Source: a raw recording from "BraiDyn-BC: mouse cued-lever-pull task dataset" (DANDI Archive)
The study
Water-restricted, head-fixed mice were trained over 15 sessions to pull a lever with the right forelimb within 1 s of a tone and hold it for a water drop, while the whole dorsal cortex was imaged. The collection (25 mice) was made to relate cortex-wide activity to movement and to behavioural change during learning.

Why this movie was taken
It is one excerpt of many, not chosen for what it shows, from training day 3 of an awake male VGluT1-Cre::Ai162 mouse, 113 days old. GCaMP6s in excitatory neurons reports population calcium, not single cells, through the intact skull. Left panel: blue-excited fluorescence, fixed contrast. Right panel: blue minus violet dF/F against each pixel's 25th percentile in this clip, -5.6% (black) to +28.0% (white); brighter = more active. Some blood-flow signal may remain on vessels. Olfactory bulbs at top, visual cortex at bottom, left hemisphere on left. 199 frames, about 0.3 s apart, each averaging 9 raw frames, so faster events are blurred; 0 to 59.4 s. Scale not recorded. Tones (0.2 s) at 3.8, 9.7, 15.6, 21.5, 27.4, 33.3, 39.2, 45.1, 51.0 and 56.9 s; sensors logged no pulls, licks or water, and body movement at 0.2-0.5 of session average.

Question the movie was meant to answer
How does activity across the dorsal cortex vary over this minute, where, and does it bear any relation to the tones?

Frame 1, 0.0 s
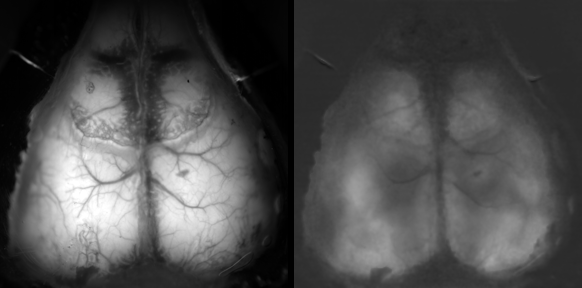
The excitatory (VGluT1) neurons of both cortical hemispheres are the system here. When they fire, calcium enters and GCaMP6s brightens, so each patch sums the cell bodies and neuropil of many neurons, weighted toward the upper layers. Frontal motor areas lie behind the olfactory bulbs, somatosensory cortex lies centrally and laterally, and visual cortex lies at the back, with retrosplenial cortex along the posterior midline. Thalamic input, long-range connections and the corpus callosum link these areas, and arousal modulates them together, so in awake mice activity commonly waxes and wanes in broad, mirrored patterns even without a stimulus. The clip asks whether tones add anything to that ongoing activity in an early-stage learner who is moving little and makes no logged pulls.

Before the first tone, the cortex is already moderately and unevenly active. Calcium is raised in both frontal motor areas, in lateral somatosensory cortex (probably around the barrel field, more strongly on the left) and in posterolateral, probably visual, cortex on both sides. The medial somatosensory territory, probably limb and trunk cortex, is quieter in both hemispheres. This rough mirror symmetry suggests spontaneous, coordinated network activity, though one frame cannot show whether it is rising or decaying. The dark branching lines are vessels, where absorption and residual blood-flow signal make the neural reading unreliable.

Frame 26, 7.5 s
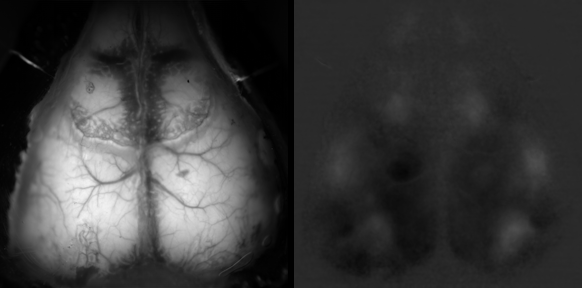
The excitatory network fires a run of broad, mirrored bursts, falls quiet, fires once more and falls quiet again. Activity across both hemispheres peaks at 0.9, 2.1 and 3.3 s, strongest in lateral somatosensory and visual cortex, and drops close to reference between the last two, at 3.0 s. By 4.8 s nearly the whole cortex is below its 25th-percentile reference, yet at 5.7 s almost all of it is active again, frontal areas most, before a second trough at 6.9 s. Each fall probably reflects loss of a shared drive, with GCaMP6s clearing slowly enough to smooth it; residual blood-volume signal could deepen the troughs.

The 3.8 s tone arrives as the 3.3 s burst is already fading, and the next burst comes about 1.9 s after it, so neither looks like a direct tone response.

Paired anterolateral bands outlast the burst at 6.3 s. By 7.5 s, weak activity sits in medial frontal, lateral somatosensory and posterior, probably visual, patches on both sides. This symmetry, well after the tone, suggests spontaneous events coordinated through callosal or common subcortical input.

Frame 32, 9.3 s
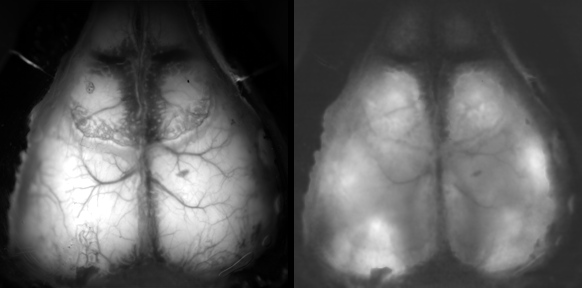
The excitatory network passes from small, shifting patches into an abrupt cortex-wide activation. The mirrored patches fade by 7.8 s except in right posterior, probably visual, cortex. Activity then appears along the posterior midline, probably in retrosplenial cortex, and in the olfactory bulbs, and by 8.4–9.0 s lateral somatosensory and posterior patches have rebuilt on both sides, followed by weaker frontal ones.

Between 9.0 and 9.3 s calcium jumps across both hemispheres, highest in left posterior and right lateral cortex and in the frontal areas. The peaks sit largely where patches were already active, suggesting that common subcortical or recurrent excitation recruited the whole cortex on top of local activity. The bulbs do not join the jump, which argues against a simple change in illumination. A synchrony this sudden could be an arousal-related event or an abnormal burst, as reported in some GCaMP6 lines; its decay should help.

It precedes the 9.7 s tone, so the tone cannot have triggered it.

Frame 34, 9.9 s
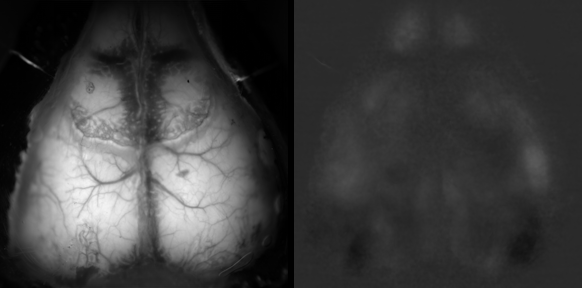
The cortical network ends its global activation almost as abruptly as it began. Calcium falls across both hemispheres by 9.6 s, and by 9.9 s most areas are near their 25th-percentile reference, with only lateral somatosensory cortex, mainly on the right, still clearly raised. Because GCaMP6s clears slowly, the shared firing was probably brief and over by about 9.6 s. The burst at 5.7 s rose and collapsed just as fast, which favours short, self-terminating synchronous events over a sustained rise in arousal, though it does not show whether they are abnormal.

Posterolateral, probably visual, cortex dips below reference on both sides, which may be inhibition or reduced excitation after the burst, perhaps deepened by residual blood-volume signal.

The olfactory bulbs stay active at an almost unchanged level, probably through mitral and tufted cells driven by sniffing, so their input differs from the cortical drive.

The 9.7 s tone falls within the 0.3 s average in which the decline first shows, so their order is unresolved; the 5.7 s burst collapsed as quickly with no tone nearby. No new cortical response appears, although the falling signal could hide a small one.

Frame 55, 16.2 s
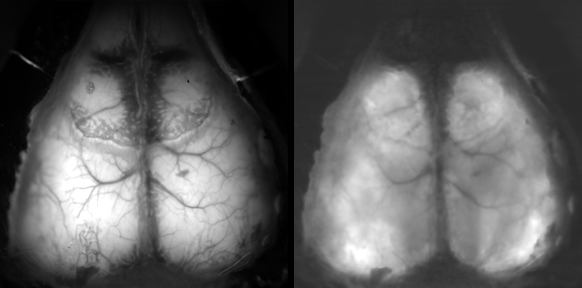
The excitatory network fires a train of cortex-wide bursts, each returning to or near quiet before the next, and the last is the largest. Activity peaks across both hemispheres at 11.4, 12.9, 14.4, 15.3 and 16.2 s, 0.9–1.5 s apart, with most areas below reference at 12.3 and 13.8 s. Small posterior patches lead several of them: paired lateral and posterior foci at 10.8 s, visual cortex, more on the right, at 12.6 s, and posterolateral with right retrosplenial cortex at 14.1 s. A posterior, perhaps visual or thalamic, drive may therefore ignite recurrent excitation that takes over the whole cortex. Medial somatosensory cortex, a low-activity pocket at 15.0 s, is recruited by 16.2 s. The spacing, with silence between events, resembles the slow synchronous activity of low arousal, though abnormal bursting could be similarly spaced.

The olfactory bulbs stay active through most of the train and fade from about 15.6 s, perhaps because sniffing changed.

The 15.6 s tone falls as the 15.3 s burst collapses; the cortex reaches reference at 15.9 s and then bursts again, at least 0.6 s after the tone. The tone could have contributed to this last burst, but the train was running before it and the strongest areas are not specifically auditory.

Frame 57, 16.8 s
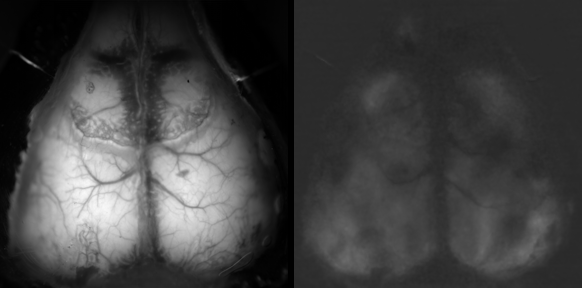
The excitatory network shuts down its 16.2 s burst across both hemispheres almost at once. Calcium is already lower everywhere at 16.5 s and close to reference in most areas by 16.8 s. GCaMP6s clears slowly, so such a steep fall implies that firing stopped sharply at or soon after 16.2 s, probably through withdrawal of shared drive together with recruited inhibition. Haemodynamic residue may steepen it.

Weak mirrored activity persists in anterolateral frontal and posterolateral, probably visual, cortex. The strongest left posterior focus falls further than its surroundings, leaving small low pockets within it, which suggests local post-burst suppression rather than uniform indicator decay. The olfactory bulbs do not follow the cortical collapse; they drift slightly down from a level already near reference, again on a separate course.

This collapse resembles those after 9.3 s and the other preceding bursts, so brief, self-terminating events recur. The burst comes at least 0.6 s after the 15.6 s tone, whereas those at 9.3 and 15.3 s peaked before their tones, so there is no consistent tone-locked timing yet.

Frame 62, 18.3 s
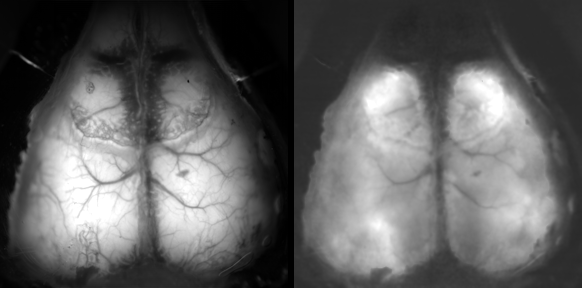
The excitatory network sinks into a quiet, regionally uneven state, then fires another cortex-wide burst, the strongest so far in frontal cortex. From 17.1 to 17.7 s, lateral somatosensory and frontal cortex fall below reference on both sides, then posterior cortex fades too. Medial somatosensory cortex, quiet at the start, becomes weakly active, first on the left and then on both sides. This mirrored suppression probably reflects withdrawn excitation and inhibition, perhaps deepened by blood-volume residue.

By 18.0 s only faint frontal rims and weak left medial and posterior patches are active, yet at 18.3 s calcium is high across both hemispheres, peaking in frontal motor and left posterior cortex. Lateral somatosensory cortex goes from below reference to strong activation within one 0.3 s step, so prior local activity is not needed for recruitment. Such abrupt synchrony keeps an abnormal, interictal-like burst plausible; in affected GCaMP6 lines such events are large, bilateral and strongest in frontal and somatosensory cortex [PMC5604087]. A common subcortical drive remains possible, and the earlier posterior-weighted bursts are less typical of interictal events. The olfactory bulbs again stay out.

The burst comes about 2.7 s after the 15.6 s tone, too late for a direct sensory response.

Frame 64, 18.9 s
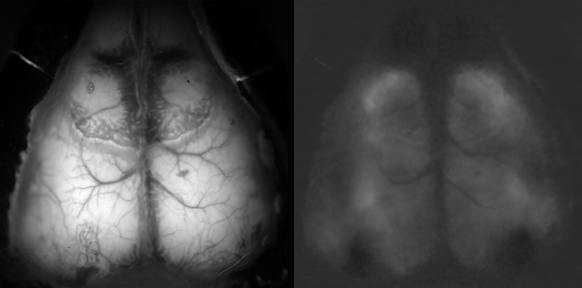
The excitatory network ends its 18.3 s burst within about 0.6 s, again without outside prompting: no tone falls between 15.6 and 21.5 s, so these shutdowns do not need one. Calcium drops across both hemispheres by 18.6 s and is near reference in most areas by 18.9 s, implying that the shared firing had largely stopped soon after 18.3 s. Weak mirrored activity outlasts it in anterolateral frontal cortex and in lateral patches at the somatosensory–visual border.

Posterolateral, probably visual, cortex instead falls below reference on both sides. On the left, a low pocket is already visible beside the posterior focus at 18.6 s. A similar paired dip followed the 9.3 s burst, so this region seems prone to post-burst suppression, probably from recruited inhibition or reduced excitability. The dip is early for blood flow evoked by this burst, though delayed flow from the 16.2 s burst could contribute.

The olfactory bulbs do not brighten here either and dip slightly, so they keep their own course through cortical shutdown.

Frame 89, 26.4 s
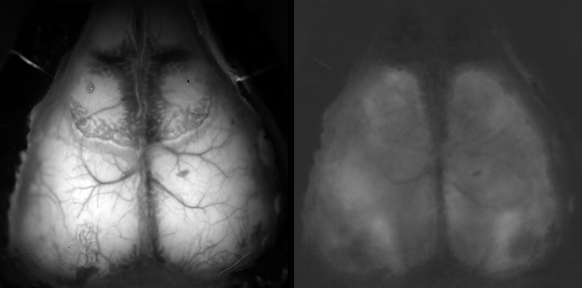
The excitatory network fires two more cortex-wide bursts, then leaves the bursting pattern for slower regional states in which front and back are active at different times. The bursts peak at 20.1 s, strongest in right posterolateral cortex, and at 21.3 s, with frontal and anterolateral cortex below reference between them at 21.0 s.

At 22.2 s visual cortex is active, more on the right, while anterolateral frontal cortex is below reference. By 22.8 s visual cortex has dropped and medial frontal and left lateral somatosensory cortex are rising; they and their right-sided partners peak at 24.0 s with posterolateral cortex still suppressed. By 25.2 s the pattern reverses, with left visual cortex strongest and anterolateral cortex low. Uniform drive cannot explain this; region-specific thalamic or corticocortical input and local inhibition probably contribute, with possible haemodynamic residue. The left bias shows that coupling between hemispheres is incomplete. These states last a second or more, unlike the brief bursts, which may mean that arousal has risen slightly. Activity is weaker and more even by 26.4 s.

The 21.5 s tone falls within the same 0.3 s average as the second burst, so their order is unresolved, but similar bursts have come without tones.

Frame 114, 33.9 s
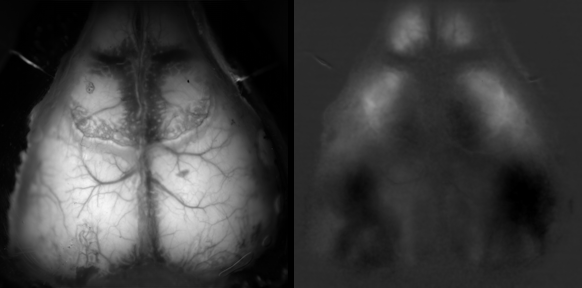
The excitatory network resumes cortex-wide bursting, with regional states in the gaps, and ends with the olfactory bulbs and anterolateral frontal cortex active together. Bursts peak at 27.3, 28.8, 30.6 and 31.8 s; medial somatosensory cortex takes a weaker part from 28.8 s, and the last burst is frontally weighted. The gaps are not uniform silence: at 28.2 s paired anterolateral bands stay active while lateral and posterior cortex fall below reference, and at 30.0 s frontal and lateral somatosensory cortex are below reference while right visual cortex stays active. Shutdown is therefore neither uniform nor fully mirrored. The last burst fades from the front first and is gone by 33.0 s.

By 33.9 s both bulbs and paired anterolateral frontal bands are strongly active, while lateral somatosensory and posterolateral cortex are at or below reference, lowest on the right. This pairing may reflect sniffing or orofacial movement, though no licks were logged; the bulbs are not simply opposite to cortex, since they were also low in the 30.0 s trough.

Bulb and left frontal signals are already emerging at 32.7 s, before the 33.3 s tone, which could only have strengthened them. The 27.4 s tone falls inside the average in which the 27.3 s burst appears, so it could have preceded or followed the onset.

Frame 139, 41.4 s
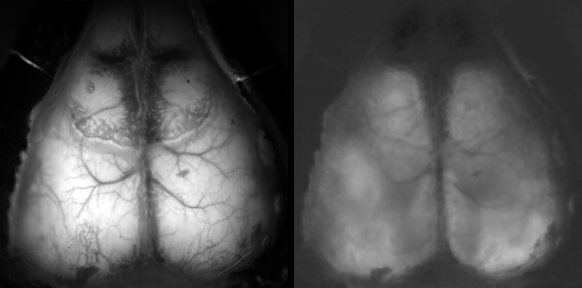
The excitatory network hands activity backward in mirrored steps without a cortex-wide burst for about 7 s, then bursts again. The anterolateral bands peak at 34.8 s and extend into lateral somatosensory cortex while the bulbs fade. By 36.3 s lateral somatosensory cortex dominates, including right-sided territory that was suppressed at 33.9 s. Visual patches join weakly from 35.4 s and clearly by 37.2 s.

Crossing the cortex takes several seconds, far too long for axonal conduction alone, so this probably reflects slowly shifting thalamic or arousal-linked excitability, or successive orofacial and whisker inputs. The paired lateral and small frontal foci at 37.2–37.8 s could be linked whisker sensory and motor areas.

At 39.3–39.6 s the whole cortex joins in, strongest in the lateral somatosensory and visual areas already active. It fades from the front, so that visual cortex alone is raised at 40.2 s while anterolateral cortex and bulbs are below reference. By 41.4 s another broad burst is under way, without the bulbs.

The step to broad activation directly follows the 39.2 s tone, so a contribution from the tone is possible here. Lateral and visual activity was already building from 38.7 s, however, and the step is largest where activity was already strong or in frontal cortex, not at the posterolateral margin nearest auditory cortex.

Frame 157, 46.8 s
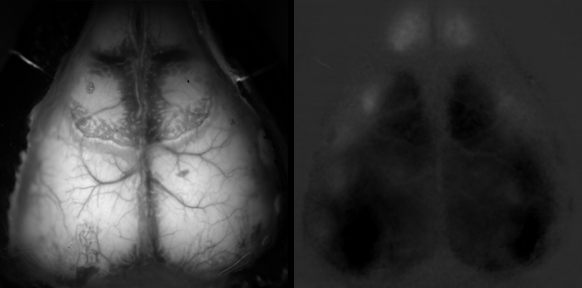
The excitatory network fires its strongest burst of the clip so far, then two weaker ones from which medial somatosensory cortex drops out. The 41.7 s peak has largely collapsed by 42.3 s. At 42.6 s paired anterolateral frontal bands brighten while lateral somatosensory cortex is below reference, and one step later, at 42.9 s, the whole cortex is active, frontal and anterolateral areas most, at about 25% above reference. This front-led burst shows that the igniting site varies, since earlier bursts grew from posterior patches. Calcium is back at reference by 43.8 s.

Bursts at 44.4 and 45.6 s involve frontal, lateral somatosensory and visual cortex. Medial somatosensory cortex, probably limb and trunk, was fully recruited at 42.9 s but now stays low on both sides through both bursts and the 45.0 s trough, with the deepest suppression moving from left to right. This suggests local inhibition or lost thalamic drive, perhaps from limb stillness, though blood-volume residue may deepen it.

By 46.8 s the olfactory bulbs and a small left anterolateral focus are active, while medial frontal and posterolateral cortex are strongly suppressed, a partial repeat of 33.9 s.

The 45.1 s tone falls in a trough and the next burst rises over the following 0.2–0.8 s. It is a candidate tone response, but it also comes about 1.2 s after the previous burst, as expected of the ongoing rhythm, and is not specifically auditory.

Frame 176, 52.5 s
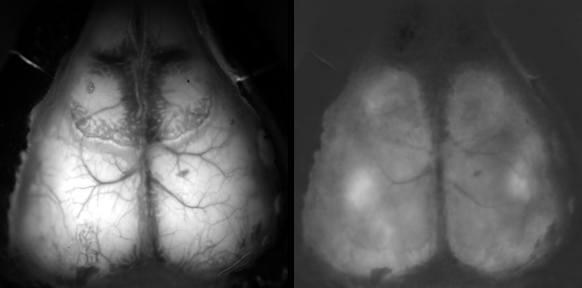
The excitatory network fires a brief broad burst, collapses, then rebuilds slowly from regional patches into a sustained activation. Calcium is high at 47.4–47.7 s except in paired medial somatosensory pockets, and by 48.6 s most of the cortex is below reference, deepest posterolaterally. The olfactory bulbs stay active through this swing, again suggesting separate, perhaps sniff-related, drive.

Recovery starts along the midline, probably in retrosplenial cortex, and in left lateral somatosensory cortex at 49.2–49.5 s, while visual cortex is still recovering from suppression. Visual cortex on both sides joins at 49.8 s, with paired frontal foci clearer by 50.7 s. Lateral somatosensory cortex is raised on both sides by 51.6 s after left visual activity has faded. This weakens the idea of a fixed backward handover; region-specific thalamic or whisker-related input could produce either order.

By 52.5 s the lateral foci have shifted backward and medially in mirror, and medial somatosensory cortex has rejoined, so its suppression is reversible. Building up over about 3 s sets this state apart from the abrupt bursts. The bulbs are now below reference.

Left lateral activity precedes the 51.0 s tone. The weaker right-sided rise follows it but was emerging at 50.7 s, and broad activation is still absent at 51.6 s, arguing against a prompt tone response.

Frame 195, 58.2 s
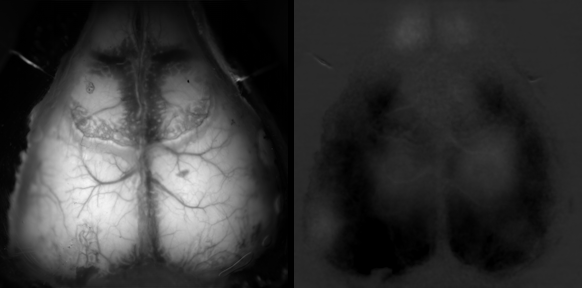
The excitatory network withdraws slowly from its midline areas, fires one more broad burst, then enters one of the deepest quiet states of the clip. By 54.3 s medial cortex is near reference while lateral somatosensory, frontal and visual areas remain active; at 55.2 s the frontal part has faded too. Activity rises again at 56.4 s and peaks at 56.7 s across both hemispheres, strongest in lateral somatosensory and visual cortex and weakest in paired medial somatosensory pockets.

Most of this is gone by 57.3 s, and at 58.2 s anterolateral, lateral and visual cortex are below reference, while medial somatosensory cortex stays near it. The suppressed territory largely matches what was just active, suggesting activity-dependent inhibition or lost excitation; delayed blood-volume residue would make a similar map. The olfactory bulbs brighten during the burst, the left more, and stay raised after the cortex falls silent.

The rise begins before the 56.9 s tone, which falls within the average that holds the peak, so the tone did not start the burst; similar collapses occurred without tones. Across all ten tones, the average change in the following 0.6 s is no larger than at randomly chosen times, so mostly spontaneous, state-linked dynamics dominate.

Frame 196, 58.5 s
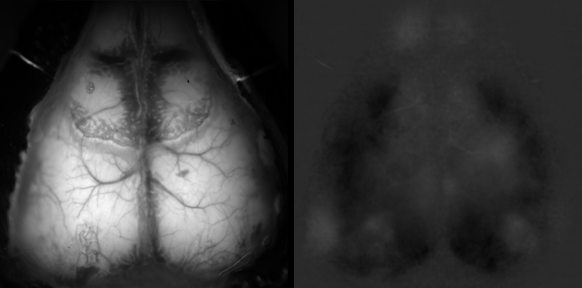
The excitatory network starts to leave its deep quiet through paired posterior sites rather than all at once. Within 0.3 s, small patches in probable visual cortex on both sides climb from well below reference to slightly above it, while more medial posterior cortex and the anterolateral bands stay suppressed, though less deeply. So rapid a local rise needs new calcium entry and is faster than blood volume usually changes, so renewed firing is likely. It is weak and mirrored, suggesting shared thalamic or callosal drive reaching areas released early from inhibition, much like the small posterior patches that preceded the bursts of the early train at 10.8–14.1 s.

The far left posterolateral margin, possibly auditory or temporal association cortex, also strengthens. It was already mildly raised at 58.2 s, so the suppression I described there spared this edge. Coming about 1.6 s after the 56.9 s tone, its rise is late for a direct sound response. The olfactory bulbs dim slightly as posterior cortex recovers.

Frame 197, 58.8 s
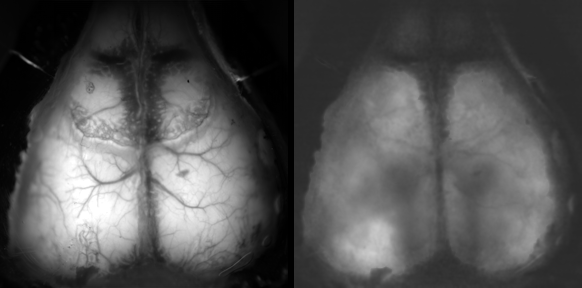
The excitatory network fires another cortex-wide burst, so the small posterior recovery at 58.5 s was the prelude to a global event, not the gradual, site-by-site exit from quiet that I suggested. Within 0.3 s calcium rises across both hemispheres, including the anterolateral and posterior areas that had just been most suppressed. As at 18.3 s, that suppression does not prevent recruitment, which again fits strong common subcortical drive or explosive recurrent excitation, possibly interictal-like.

Left, probably visual, cortex responds most, around its earlier weak patch, and its raw fluorescence brightens too, so subtraction alone does not create the peak. The matching right patch is amplified far less, so prior activity does not set burst size by itself. Paired medial somatosensory pockets, spared by the preceding suppression, are now recruited least, pointing to weaker input or local inhibition there.

The olfactory bulbs again do not join. The burst comes about 1.9 s after the 56.9 s tone, too late for a direct sensory response.

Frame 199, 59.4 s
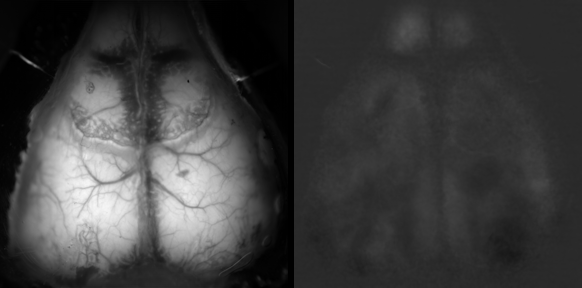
The excitatory network shuts down its burst within about 0.6 s, and the shutdown begins in the area that responded most. By 59.1 s left, probably visual, cortex has lost much of its peak while frontal and lateral areas fall less; most of the cortex then drops to near its reference by 59.4 s. With GCaMP6s clearing slowly, firing probably stopped around 58.8 s, through recruited inhibition and lost shared drive. The raw left posterior signal dims too, supporting a real calcium decline, though haemodynamic residue may steepen it.

Paired retrosplenial strips and a right lateral patch stay weakly active. The deepest suppression is in right posterolateral cortex, not in the stronger left focus, so post-burst suppression does not simply scale with local burst size; this weakens my activity-dependent account at 58.2 s.

The olfactory bulbs brighten as cortex quiets, the left more, perhaps through sniffing. No tone accompanies this shutdown, so the clip ends with another apparently self-terminating burst.

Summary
Excitatory neurons across the dorsal cortex share recurrent, callosal and thalamic connections, and arousal sets their common excitability. GCaMP6s reports their summed calcium. In this quiet mouse the network alternated between trains of cortex-wide bursts and slower regional states.

About 25 abrupt bursts occurred, typically 1–2.5 s apart: thirteen up to 21.3 s, four at 27.3–31.8 s, six at 39.3–47.4 s, and two at 56.7 and 58.8 s. Each lost most of its signal within about 0.6 s, probably through recruited inhibition and loss of shared drive, often leaving the cortex at or below reference. Frontal cortex peaked highest at 42.9 s, about 25% above reference. Some bursts grew from posterior patches (10.8–14.4 s), others from anterolateral bands (42.6–42.9 s).

Between trains, regions separated. Front and back alternated at 22.2–25.2 s, activity passed backward from anterolateral to visual cortex at 33.9–39.0 s, and paired lateral somatosensory foci stood out at 52.5 s. Medial somatosensory cortex dropped out at 44.1–48.0 s, then rejoined. The olfactory bulbs followed their own course.

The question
The movie answers this largely. Activity varies mostly as one bilateral signal (left–right correlation 0.86–0.98 by area), from near-silence (4.8, 48.6 s) to global activation (2.1, 18.3, 42.9 s), with regional patterns in visual, lateral somatosensory and frontal cortex between trains.

I saw no consistent tone response. The average change in the 0.6 s after a tone was no larger than at random times. Bursts followed the 39.2 and 45.1 s tones closely, but post-tone bursts were no more frequent than shuffled burst intervals predict. Six of ten tones fell during or just after a burst peak, against about 2.5 expected (p about 0.01); I found this by looking, so it needs testing in other sessions, perhaps as anticipation of regular tones. Ten tones, 0.3 s averaging and auditory cortex at the edge of view could hide a small response. With no pulls logged, movement-related activity cannot be assessed.

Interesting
1. Bursts recruited nearly the whole cortex within 0.3–0.6 s, even from suppression (18.3, 58.8 s). Low arousal is one cause: hemisphere-scale waves become fewer as mice wake [PMC10015011]. The same mouse on days 8 and 13, moving more, showed only four and three such bursts in a minute, and two other mice two or none. Interictal-like events are the rival: in some GCaMP6 lines they are large, bilateral and mostly anterolateral [PMC5604087]. Here the strongest area varied, often visual, which fits that less well but does not exclude it. I am confident of the abruptness, not the cause. Unaveraged frames, electrocorticography, pupil tracking and indicator-free littermates would help.

2. The olfactory bulbs stayed largely out of the bursts. They neither rose reliably with cortex nor brightened reliably as it fell quiet; they were raised at 33.9 and 46.8 s but low at 30.0 s. Sniffing may drive them separately. The dissociation is fairly secure, though dim tissue is damped in this display; sniffing is a guess. Recording respiration, then blocking nasal airflow, would test it.

3. Posterolateral cortex repeatedly fell below reference after activation (9.9, 18.9, 46.8 s), with a side bias unrelated to burst size at 59.4 s. This may be local inhibition or imperfect blood-volume correction. Confidence is moderate for the dips, low for inhibition. Electrode recordings there and a GFP control mouse would distinguish them.

